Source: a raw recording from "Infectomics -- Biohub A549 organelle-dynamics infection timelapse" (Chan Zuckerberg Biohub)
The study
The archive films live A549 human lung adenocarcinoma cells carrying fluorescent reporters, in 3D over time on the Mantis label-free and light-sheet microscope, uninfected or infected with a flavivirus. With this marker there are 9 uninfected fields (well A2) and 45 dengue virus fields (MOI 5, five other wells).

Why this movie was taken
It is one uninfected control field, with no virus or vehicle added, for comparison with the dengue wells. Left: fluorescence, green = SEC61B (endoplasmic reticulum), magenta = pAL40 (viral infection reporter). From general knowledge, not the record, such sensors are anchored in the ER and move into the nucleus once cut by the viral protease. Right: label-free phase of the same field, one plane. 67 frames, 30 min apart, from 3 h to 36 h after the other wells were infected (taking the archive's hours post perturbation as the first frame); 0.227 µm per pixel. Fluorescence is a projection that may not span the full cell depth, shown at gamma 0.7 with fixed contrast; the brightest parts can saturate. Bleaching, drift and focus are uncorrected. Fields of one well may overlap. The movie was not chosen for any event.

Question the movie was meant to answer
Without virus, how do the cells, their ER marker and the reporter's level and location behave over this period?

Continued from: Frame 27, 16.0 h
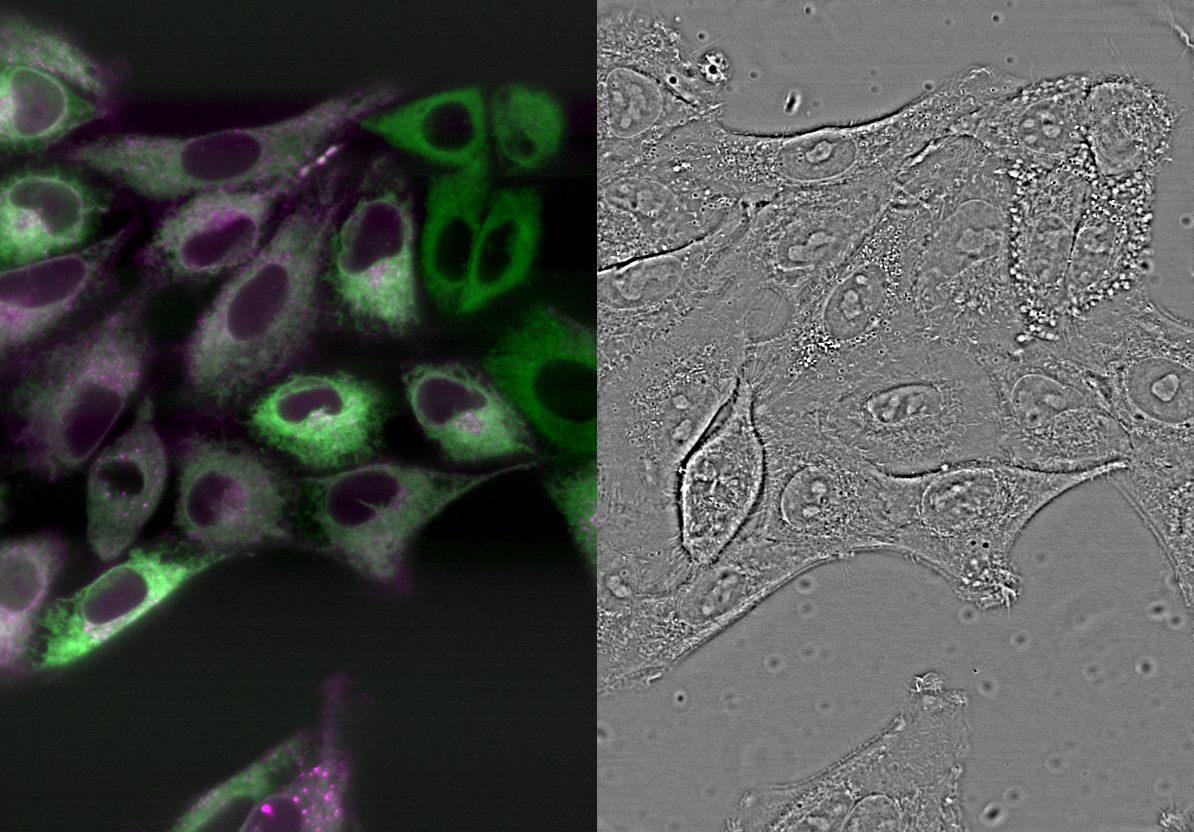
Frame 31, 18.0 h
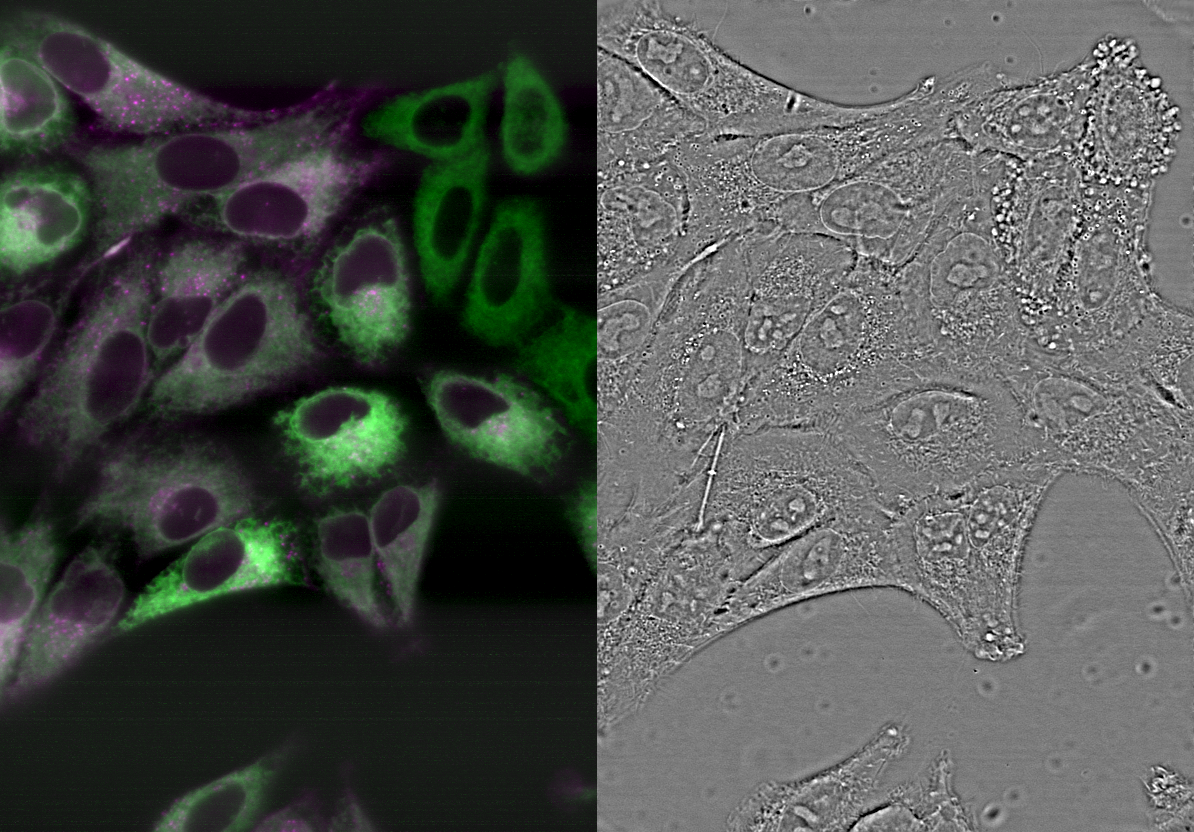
Two more uninfected cells divide, and the reporter stays mainly cytoplasmic through both mitoses. The spindle-shaped cell suspected of prometaphase has split by 16.5 h, and its daughters already have small, creased, SEC61B-rimmed nuclei. One then moves up between its neighbours. At the free margin, an ER-filled fold deepens in the tailed cell's nucleus as it rounds. The cell is furrowed by 17.0 h, and both daughters are respread with rimmed nuclei by 17.5 h. The fold may be the envelope invagination seen near centrosomes in prophase of other cells. A notch alone is not predictive, since the bright interior SEC61B cell keeps one without dividing.

Between them, a pAL40 cell contracts, and its puncta lie over the nucleus from 16.5 to 17.5 h. As it flattens they shift aside, leaving a clear nucleus, so this was probably overlap, not cleavage.

Blebbing had not settled in the top SEC61B-only cells: one blebs heavily again from 16.5 h.

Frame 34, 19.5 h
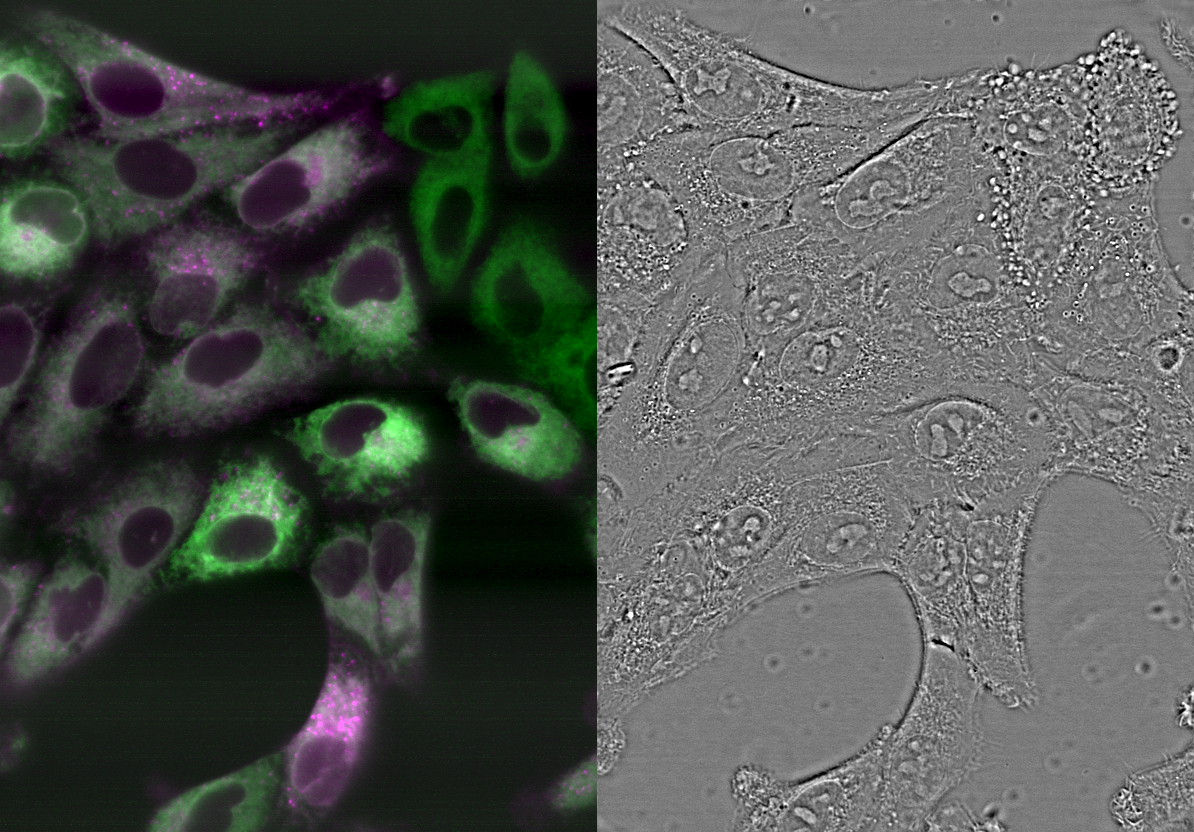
The uninfected island has joined the cells below it. The paired daughters at the free margin extend their tip as a strong pAL40 expressor reaches up. They touch by 18.5 h at a ruffled point, and by 19.5 h the newcomer's body and nucleus have moved up behind the contact. The smooth concave edge beside this bridge suggests actomyosin tension between adhesions, as at the earlier contact.

The bright SEC61B cell along that margin reorients: its trailing point thins to a tail by 19.0 h and is gone by 19.5 h, while its ER spreads as a fine network toward the island's interior. The tail probably held on by late-releasing adhesions.

One of the lower SEC61B-only pair stops blebbing and flattens, its ER signal dimming, probably because the cell thins. The other still blebs, as does the top cell.

The newcomer tests high reporter dose: its puncta and diffuse pAL40 remain brighter in the cytoplasm than over the nucleus, giving no sign of cleavage.

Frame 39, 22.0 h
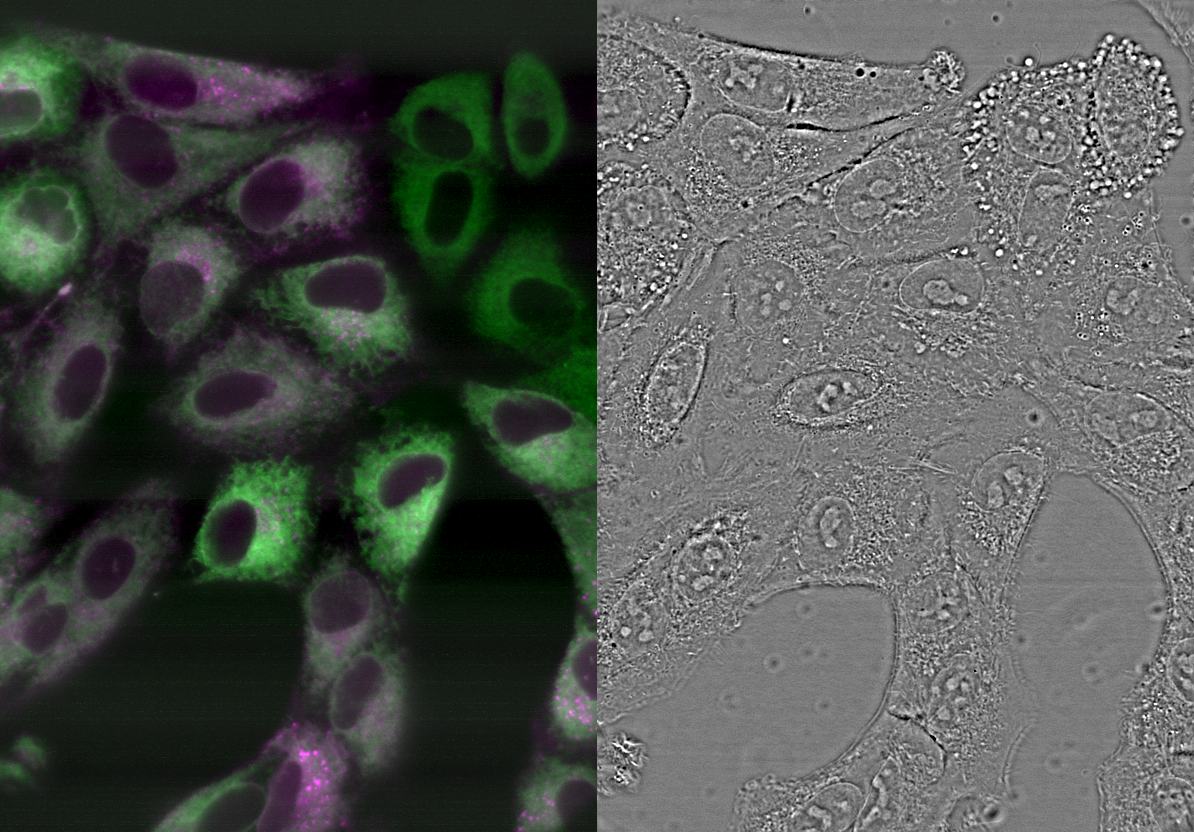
The uninfected bridge is consolidating by rearrangement, with no new division evident. Its paired daughters, side by side until 20.0 h, slide past each other and stand in file by 22.0 h. The strong pAL40 newcomer shortens and shifts back down but keeps its contact, so the bridge is now built largely from the daughters' bodies. Smooth concave edges still fit tension carried across adhesions.

The bright SEC61B cell with the notched nucleus turns gradually from 20.0 h and moves to the gap's edge, drawing its ER into a point along it. Its notch becomes shallower, again linking nuclear form to cell shape.

At the upper margin, the long pAL40 process draws back from the blebbing SEC61B-only cells, leaving a ruffled knob at its tip by 21.5–22.0 h. The remaining blebber of the lower SEC61B-only pair largely smooths and spreads, while the upper two still bleb with intact nuclei, more consistent with persistent contractility than death.

pAL40 stays mainly cytoplasmic. The newcomer's puncta remain beside its reshaping nucleus, whose haze never exceeds the cytoplasm.

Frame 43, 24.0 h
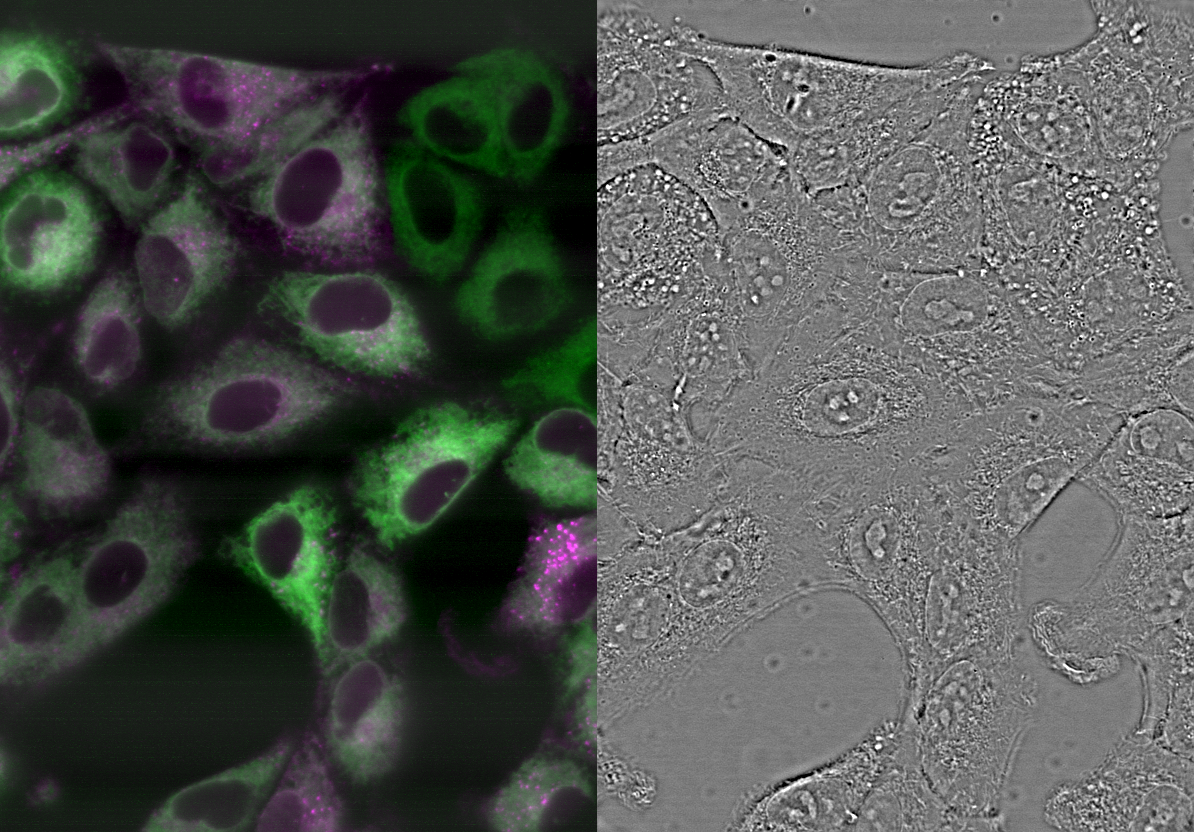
Two more uninfected cells divide almost together. In the upper and left parts of the island, two flat pAL40 cells with rimmed nuclei at 22.5 h have contracted by 23.0 h. Each now has an irregular slit in its ER, and the left cell shows a bar in phase, probably its metaphase plate. By 23.5 h both have split, and SEC61B rims the compact daughter nuclei. These cells stay polygonal rather than spherical, perhaps because attachments hold them. The daughter nuclei carry a visible pAL40 haze, but it does not clearly exceed the cytoplasm, so cleavage is unsupported.

The upper SEC61B-only pair loses its heavy blebs mainly between 22.5 and 23.0 h and spreads, confirming that prolonged blebbing was survivable.

Around the gap, the notched-nucleus cell swings its ER inward while its nucleus, now nearly oval, slides along a taut straight edge. The other bright SEC61B cell drives a point down beside the bridge. Opposite them, a punctate strong expressor extends a curled, ruffling protrusion with pAL40 but little SEC61B, so some reporter may lie outside the ER.

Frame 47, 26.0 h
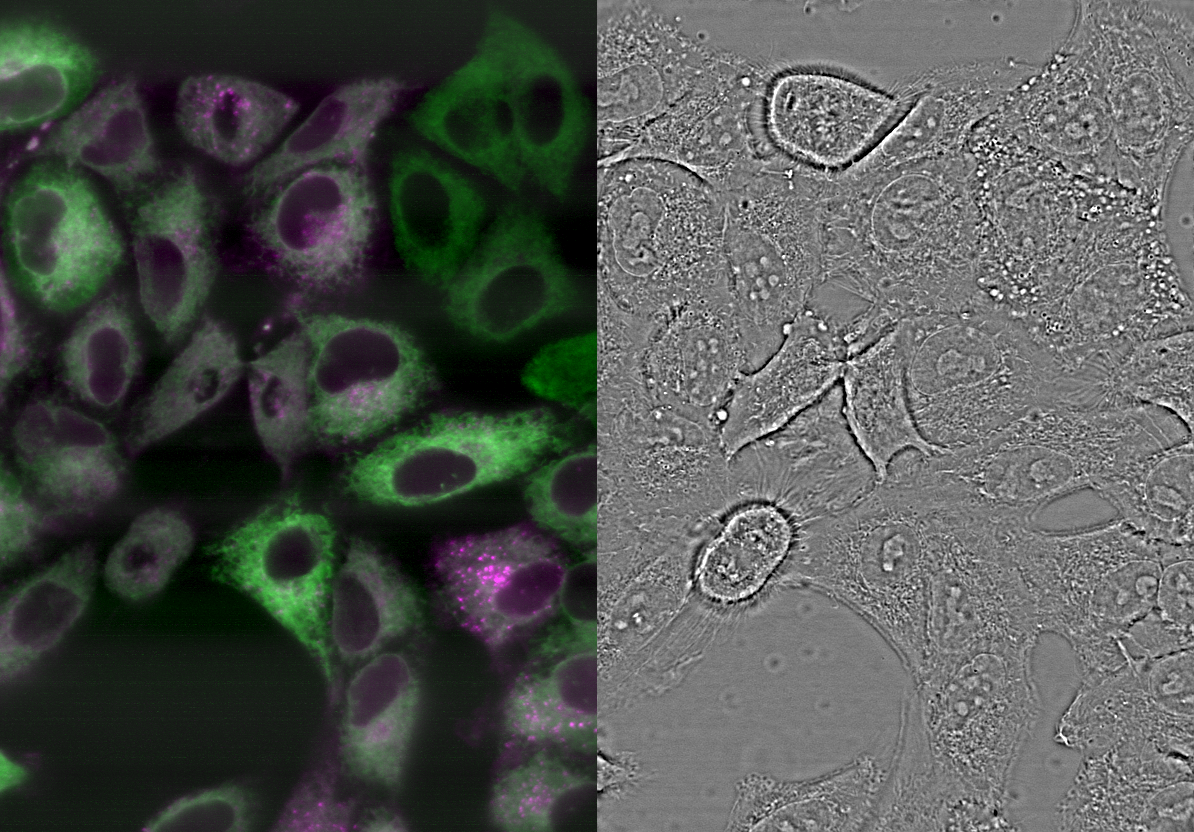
Another burst of mitosis runs through the uninfected island. The central pAL40 cell keeps a rimmed nucleus until 25.0 h, but at 25.5 h its ER surrounds two ragged voids, perhaps separating chromosome sets. By 26.0 h it is two tapered daughters with small, irregular nuclei, joined at a narrow point that is probably the intercellular bridge. The left-hand cell's nucleus is a smooth oval at 25.0 h, but at 25.5 h a new ER-filled cleft cuts it nearly in two. By 26.0 h this cell has rounded with no clear envelope, still held by radiating retraction fibres, so the fold came just before mitosis, as in the earlier tailed cell, and again fits invagination of the envelope in prophase. The upper-edge cell contracts around an irregular slit, also probably in mitosis. Its puncta overlie the nucleus at 25.0–25.5 h, so such gathering precedes some divisions but not all.

The punctate strong expressor withdraws its curled protrusion, then sends a new one across the gap by 25.5 h. Its body broadens behind the contact, leaving a small lens-shaped opening. Its nuclear haze increases in places but stays below the cytoplasmic pAL40, giving no evidence of cleavage.

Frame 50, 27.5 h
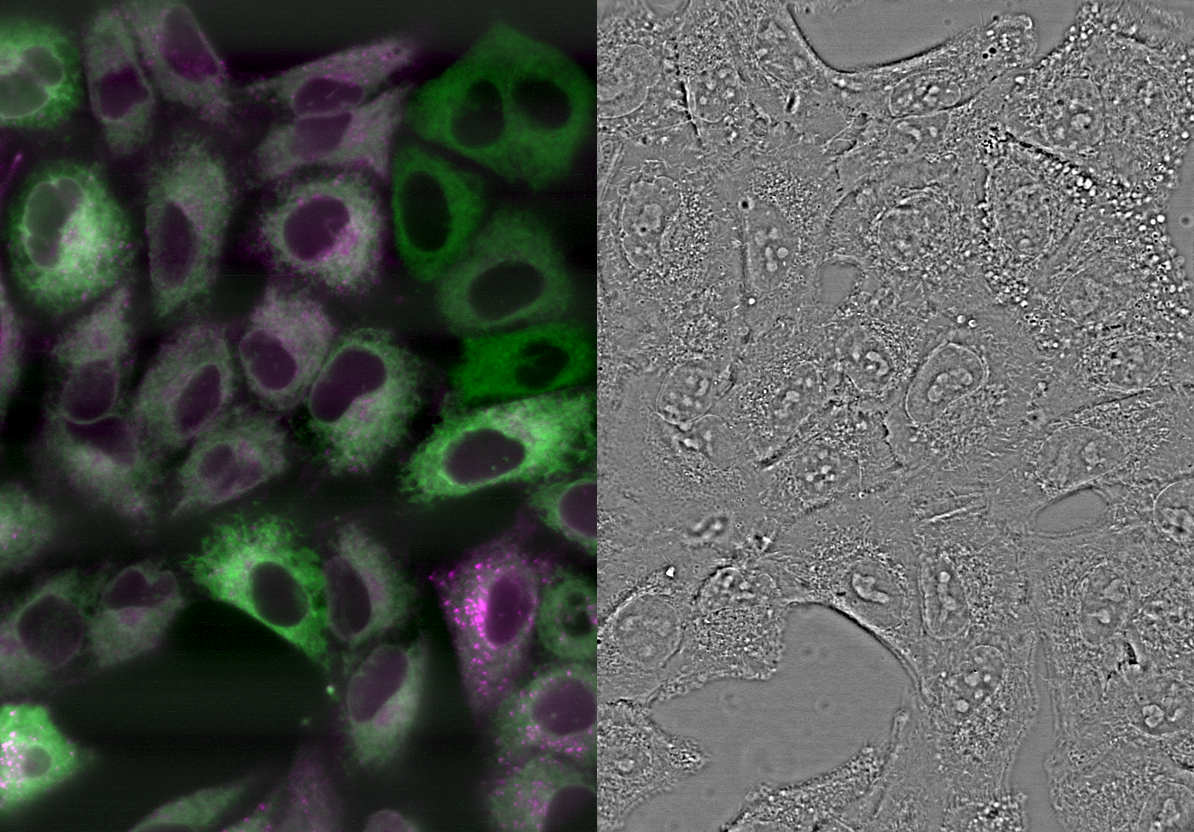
The mitotic burst resolves quickly, with pAL40 still mainly cytoplasmic afterward. By 26.5 h the upper-edge cell has split into two angular daughters joined by a narrow bridge, and the rounded left-hand cell is already two cells with rimmed nuclei, confirming both mitosis calls. The central daughters also have smooth, rimmed nuclei by then. All three pairs respread by 27.5 h, but some new nuclei are creased or lobed, probably because their envelopes are still expanding and reshaping. Two cells at the field's margin may also have divided with their sisters out of view: a SEC61B-only cell is rounded at 26.5 h and flat with an irregular nucleus by 27.0 h, and a cell beside the strong expressor is contracted, with ragged ER and no clear nucleus, at 27.0 h and has a small rimmed nucleus by 27.5 h.

The bright SEC61B cell withdraws its point from the bridge by 27.5 h, leaving small ER-containing remnants, probably on retraction fibres. The punctate strong expressor elongates and its nucleus turns, while its puncta line up along one flank. Its nucleus shows no sustained reporter gain, despite high expression.

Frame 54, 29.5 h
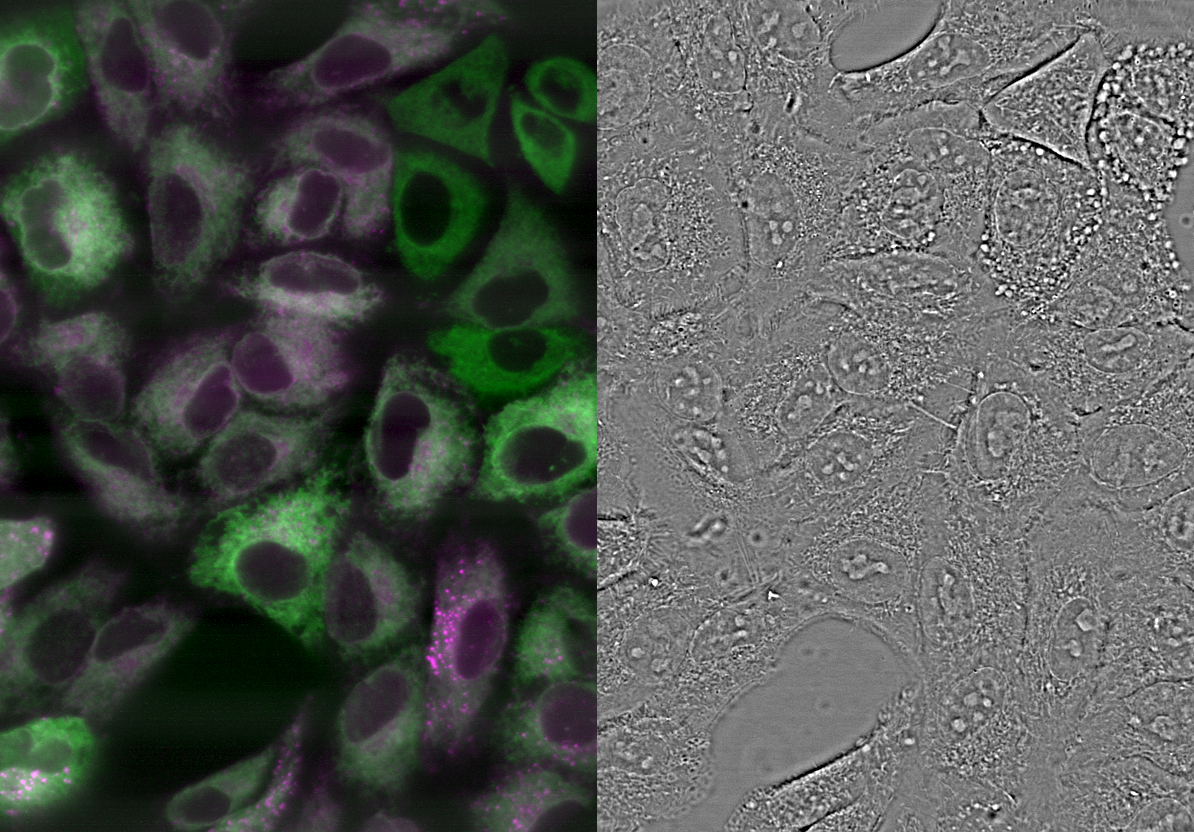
Two more uninfected cells divide, and pAL40 stays mainly cytoplasmic in the reporter-positive one. The upper central pAL40 cell and one of the upper SEC61B-only pair are rounded by 28.0 h, the pAL40 cell held by radiating retraction fibres, its ER in ragged sheets. By 28.5 h both are dividing and blebbing vigorously, probably as cortical tension peaks during cytokinesis. SEC61B rims the daughter nuclei by 29.0 h. One pAL40 daughter's nucleus looks two-chambered then but is a single smooth oval by 29.5 h, supporting the idea that early lobing can reflect unfinished envelope reshaping. The SEC61B-only divider was probably one of the earlier blebbers, so that state did not block proliferation. Its neighbour contracts into a taut triangle with an irregular nuclear void by 29.5 h, perhaps entering mitosis.

Openings between cells are also closing: the lens-shaped one is gone by 28.5 h, and the large gap shrinks as its borders advance. The punctate strong expressor elongates without sustained nuclear reporter gain.

